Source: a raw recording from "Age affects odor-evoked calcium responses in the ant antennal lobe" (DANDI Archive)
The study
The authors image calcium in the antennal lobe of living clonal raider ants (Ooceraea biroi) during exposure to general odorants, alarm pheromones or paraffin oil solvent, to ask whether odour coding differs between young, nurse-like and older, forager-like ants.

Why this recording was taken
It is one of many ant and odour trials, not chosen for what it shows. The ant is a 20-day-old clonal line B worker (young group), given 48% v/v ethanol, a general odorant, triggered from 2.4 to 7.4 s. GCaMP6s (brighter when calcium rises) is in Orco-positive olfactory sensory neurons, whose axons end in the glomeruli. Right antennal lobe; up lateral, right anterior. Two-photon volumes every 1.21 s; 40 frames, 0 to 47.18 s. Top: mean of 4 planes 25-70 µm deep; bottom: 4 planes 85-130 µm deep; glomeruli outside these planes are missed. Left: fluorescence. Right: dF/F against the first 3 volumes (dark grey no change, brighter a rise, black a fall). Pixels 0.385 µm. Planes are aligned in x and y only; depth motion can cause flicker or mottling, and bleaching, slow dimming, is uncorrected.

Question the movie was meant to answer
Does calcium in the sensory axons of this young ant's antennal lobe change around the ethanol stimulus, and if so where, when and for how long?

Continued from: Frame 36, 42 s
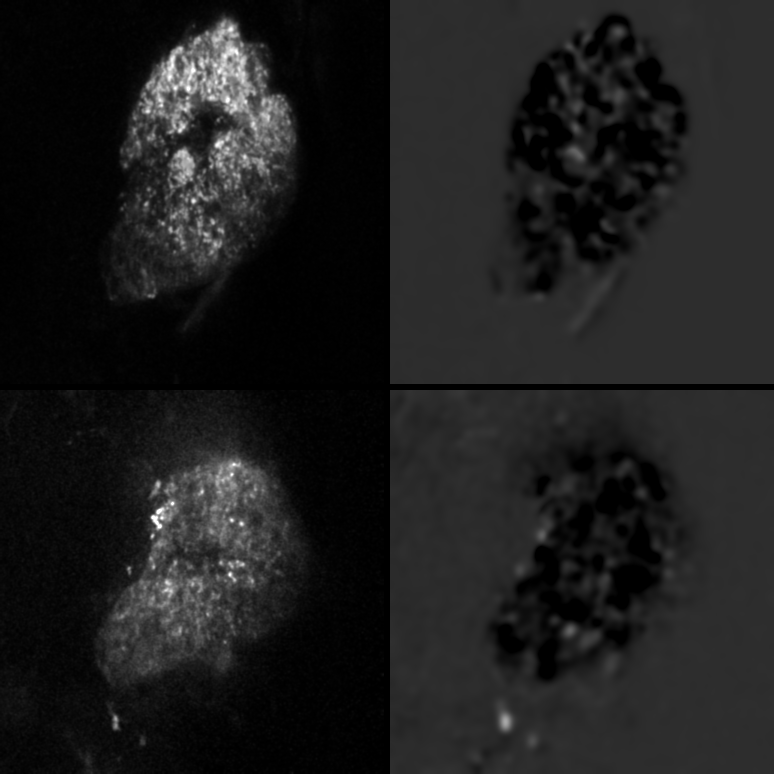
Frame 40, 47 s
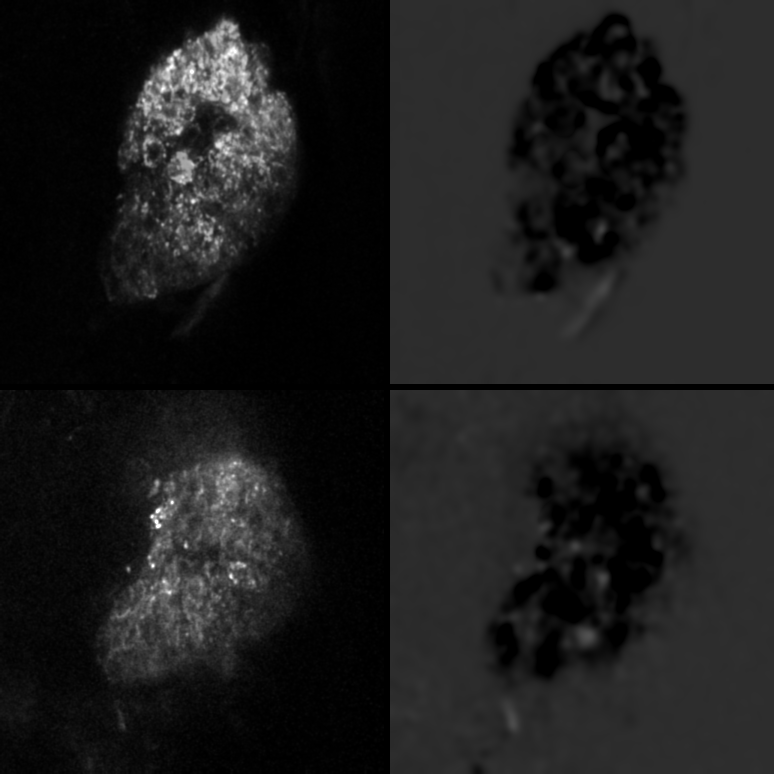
The sensory terminals end the recording at rest, with no new glomerular calcium response 40 s after ethanol stopped. The brain keeps its outline after the jolt but still shifts slightly in depth. The rim-labelled glomerulus beside the compact bright one, on its posterior side, was lost at the jolt, returns by 44 s and stays through 47 s without a matching dF/F rise, so its shell of axon terminals has probably re-entered the planes rather than gained calcium. The medial process stays above baseline, changing shape, and the spot medial to the deep lobe dims, flares at 46 s and fades again.

Falls persist at both depths, consistent with offset plus bleaching. A small deep medial patch brightens at 47 s; spontaneous firing remains possible, but it is far too late for ethanol.

Overall, this young ant shows a weak, probable ethanol response from about 7 to 15 s, in the superficial lateral sector and posterior edge and in lateral and central parts of the deep lobe. It is small and overlaps with movement, so one trial cannot prove it, and glomeruli outside the planes cannot be judged.

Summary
Odorant receptor neurons carry smell from the antenna to glomeruli in the antennal lobe. There, spikes admit calcium that drives transmitter release onto second-order neurons. GCaMP6s in the Orco-positive axon terminals reports this input, so a recruited glomerulus should brighten and then decay after the odour ends.

The terminals showed only mottling before ethanol. Late in the pulse (2.4 to 7.4 s), a weak rise began. The superficial lateral sector peaked at 8 s and was over by about 11 s, while a posterior-edge strip rose from 5 s and lasted until about 15 s. In the deep lobe, a lateral patch jumped at 7 s, peaked 38% above baseline at 8 s and faded to its starting level by 24 s; a central group rose less and was over by 18 s. Afterwards, small rises came and went out of step while falls spread, probably through depth movement plus bleaching, which left the lobe about 20% dimmer by the end. At 40 s the brain jolted, changing which glomeruli lay in the planes, then largely sprang back by 42 s. A rim-labelled glomerulus beside the compact bright one, in view for most of the recording, was lost in the jolt and returned by 44 s.

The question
Probably yes, but weakly. Calcium seems to rise from about 7 s in the superficial lateral sector and posterior edge and in lateral and central parts of the deep lobe, for a few seconds superficially and about 10 s or more deep. Three things support this: deep rises greatly outnumbered falls, the superficial pattern matched another ethanol trial on the same ant in place and time, and another young ant's superficial lateral sector also rose with ethanol. The deep match between the two trials was weaker, and the brain shifted in depth in the volume where the rise began, so movement contributes. The same ant's isopropanol trial gave a far larger, lasting response, showing that its terminals can respond strongly.

Other changes are not ethanol responses. The deep posterior margin rose at 4 s but brightened again at 31 to 38 s without odour. The largest dF/F change, at 40 s, accompanied altered glomerular outlines and was movement. Without a solvent trial, a response to airflow or an odour-triggered movement remains possible, and glomeruli outside the planes cannot be judged.

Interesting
1. Several glomeruli have labelled rims and dim cores, clearest in the one beside the compact bright glomerulus. Sensory axons may end mainly in an outer shell, leaving the core to other neurons, as described in honeybees (PMC4148592). I am moderately sure, although single planes can mislead. High-resolution stacks with synaptic and projection-neuron labels would test it.

2. The compact glomerulus beside the central gap stays bright but becomes a crescent at 40 s. It could hold denser axons, more indicator or higher resting calcium. One part is smooth and hardly dims while the lobe loses about a fifth of its signal, so the detector may be saturated there and could hide a calcium rise. A calcium-independent fluorophore and lower laser power would separate these.

3. The probable response outlasts the trigger by several seconds. Lingering ethanol, continued firing or slow calcium clearance could explain it; I am unsure which. Measuring vapour at the antenna while recording sensory spikes would tell, and interleaved solvent trials would show how much is movement.

